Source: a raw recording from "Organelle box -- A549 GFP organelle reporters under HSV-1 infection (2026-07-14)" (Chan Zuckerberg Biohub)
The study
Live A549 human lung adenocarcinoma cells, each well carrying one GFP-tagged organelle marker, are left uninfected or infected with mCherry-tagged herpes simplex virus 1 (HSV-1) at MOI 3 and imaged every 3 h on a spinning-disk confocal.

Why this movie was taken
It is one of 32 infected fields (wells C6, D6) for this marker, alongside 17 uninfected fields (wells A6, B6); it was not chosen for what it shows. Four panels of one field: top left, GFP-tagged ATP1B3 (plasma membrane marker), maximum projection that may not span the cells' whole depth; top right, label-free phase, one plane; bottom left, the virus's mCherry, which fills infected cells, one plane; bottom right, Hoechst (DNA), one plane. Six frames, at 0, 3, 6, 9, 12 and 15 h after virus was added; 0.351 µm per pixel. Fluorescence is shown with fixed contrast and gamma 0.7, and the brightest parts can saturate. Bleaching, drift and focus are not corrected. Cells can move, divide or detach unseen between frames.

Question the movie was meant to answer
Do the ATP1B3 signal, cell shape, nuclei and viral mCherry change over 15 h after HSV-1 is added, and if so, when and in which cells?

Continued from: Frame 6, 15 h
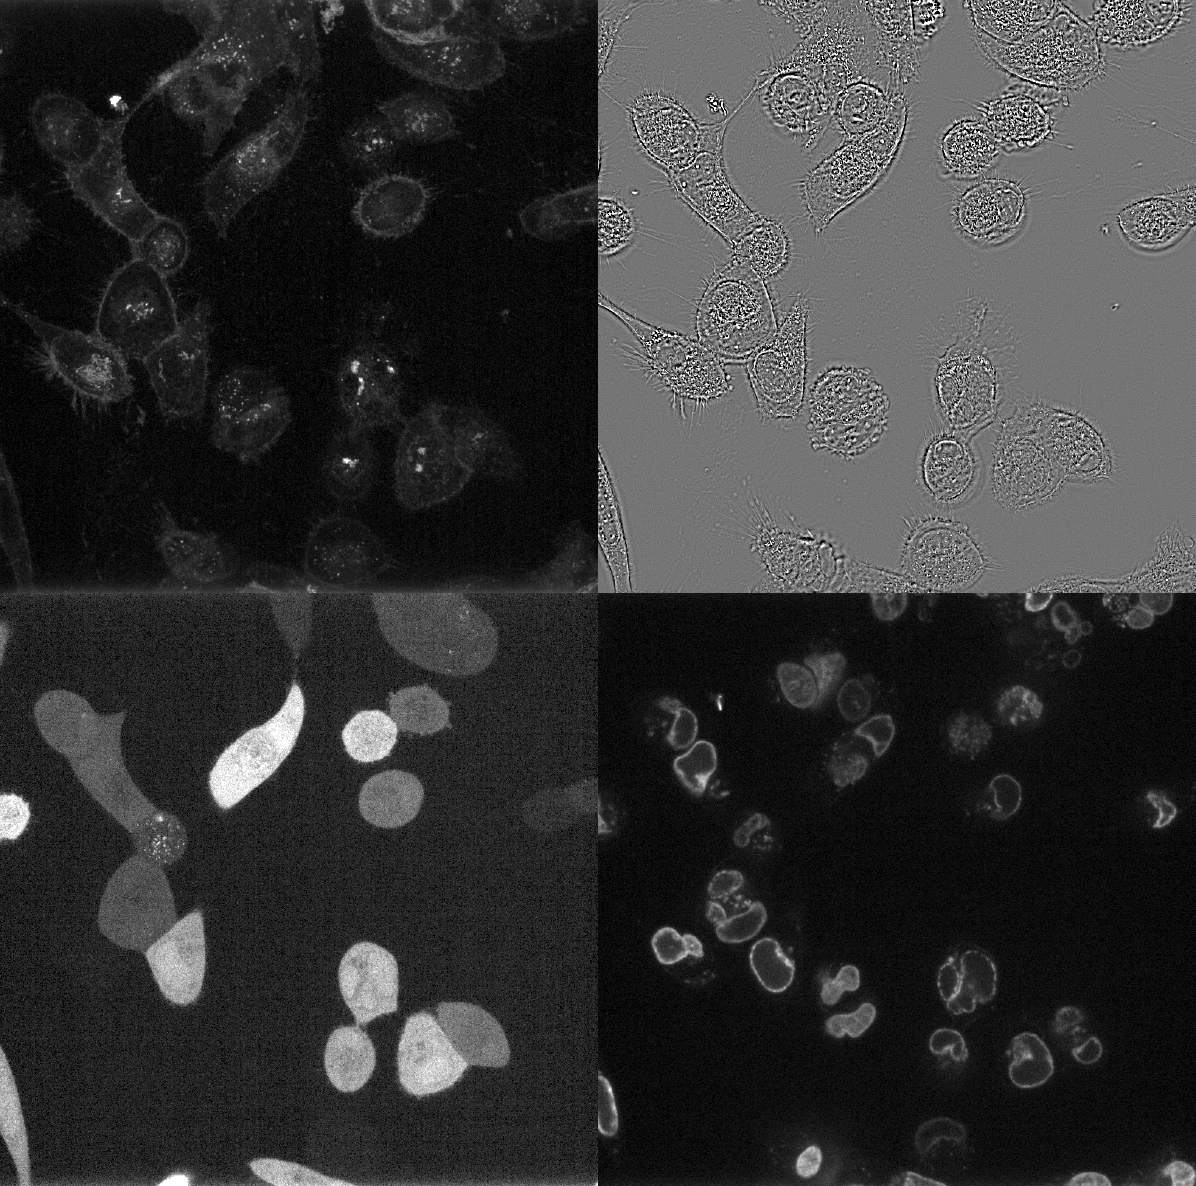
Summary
HSV-1 uses the host nucleus to transcribe and replicate its genome, and these A549 cells show nucleus, shape and membrane traffic changing along with viral expression. At 0 h they form a joined sheet, with ATP1B3 on the cell surfaces and in puncta. By 3 h some cells retract, leaving probable retraction fibres, and a few nuclei show sharp Hoechst rims. By 6 h the sheet has split; mCherry is clear in two cells and just emerging in at least two more. About a dozen are positive by 9 h. From 9 to 12 h signal builds mostly within infected cells while the sheet makes its largest retreat, and at 15 h late starters are still switching on. This asynchrony probably reflects unequal doses and start times, although spread can't be excluded. From 9 h, many nuclei become dark interiors with DNA rims, consistent with replication compartments pushing chromatin outward. Cells round or narrow unevenly, while surface ATP1B3 dims and perinuclear clusters brighten by 15 h in some cells.

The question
Largely answered for timing, less so for cause. Viral mCherry clearly changes: no clear signal at 0 and 3 h, bright in two cells and faint in at least two at 6 h, then widespread and brighter from 9 to 15 h; three uninfected fields stay dark. Nuclei go from textured to rimmed and hollow, best shown at 9–15 h and mainly in positive cells, some barely above background; uninfected nuclei stay filled and some cells divide. Cell shape changes from 3 h, before the reporter. Cover falls from about 76% to 45%, whereas uninfected sheets close to about 98%, so retraction goes with infection even though some retracting cells are mCherry-negative. ATP1B3 signal falls by about 77% here and in two other infected fields, against about 35% in uninfected ones, so bleaching is only part. Loss of surface protein is likely, but cell thickness and the projection's limited depth prevent a firm claim, and dimming doesn't follow reporter level cell by cell.

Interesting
1. Nuclear remodelling may begin before readily detectable mCherry. The first two positive cells had Hoechst rims at 3 h, and a spiky cell is fully hollow at 15 h with only a trace of reporter. Replication may outrun reporter build-up; moderately sure for the late case, less for 3 h, when uninfected cells can look similar. Test with ICP4 and ICP8 staining, with and without a viral polymerase inhibitor.

2. ATP1B3 clusters gather beside the remodelled nucleus rather than with cytoplasmic Hoechst puncta: the two patterns don't coincide in the edge cell or the bright round cell at 9 h, but by 15 h the edge cell's clusters lie along the DNA-rich folds between its nuclear lobes. Internalised or retained pump may collect at the Golgi or late endosomes there. Low confidence, because a projection is being compared with one plane. Test with LAMP1 and TGN46 co-staining, plus surface-ATP1B3 uptake.

3. The blebbed cell stays rounded and mCherry-negative from 9 to 15 h, with two lobed, unhollowed nuclei, beside infected cells. It may be stressed, or blocking infection early; the persistence is clear but the cause unknown. Test with caspase and membrane-integrity dyes, then stain for capsids and ICP0.

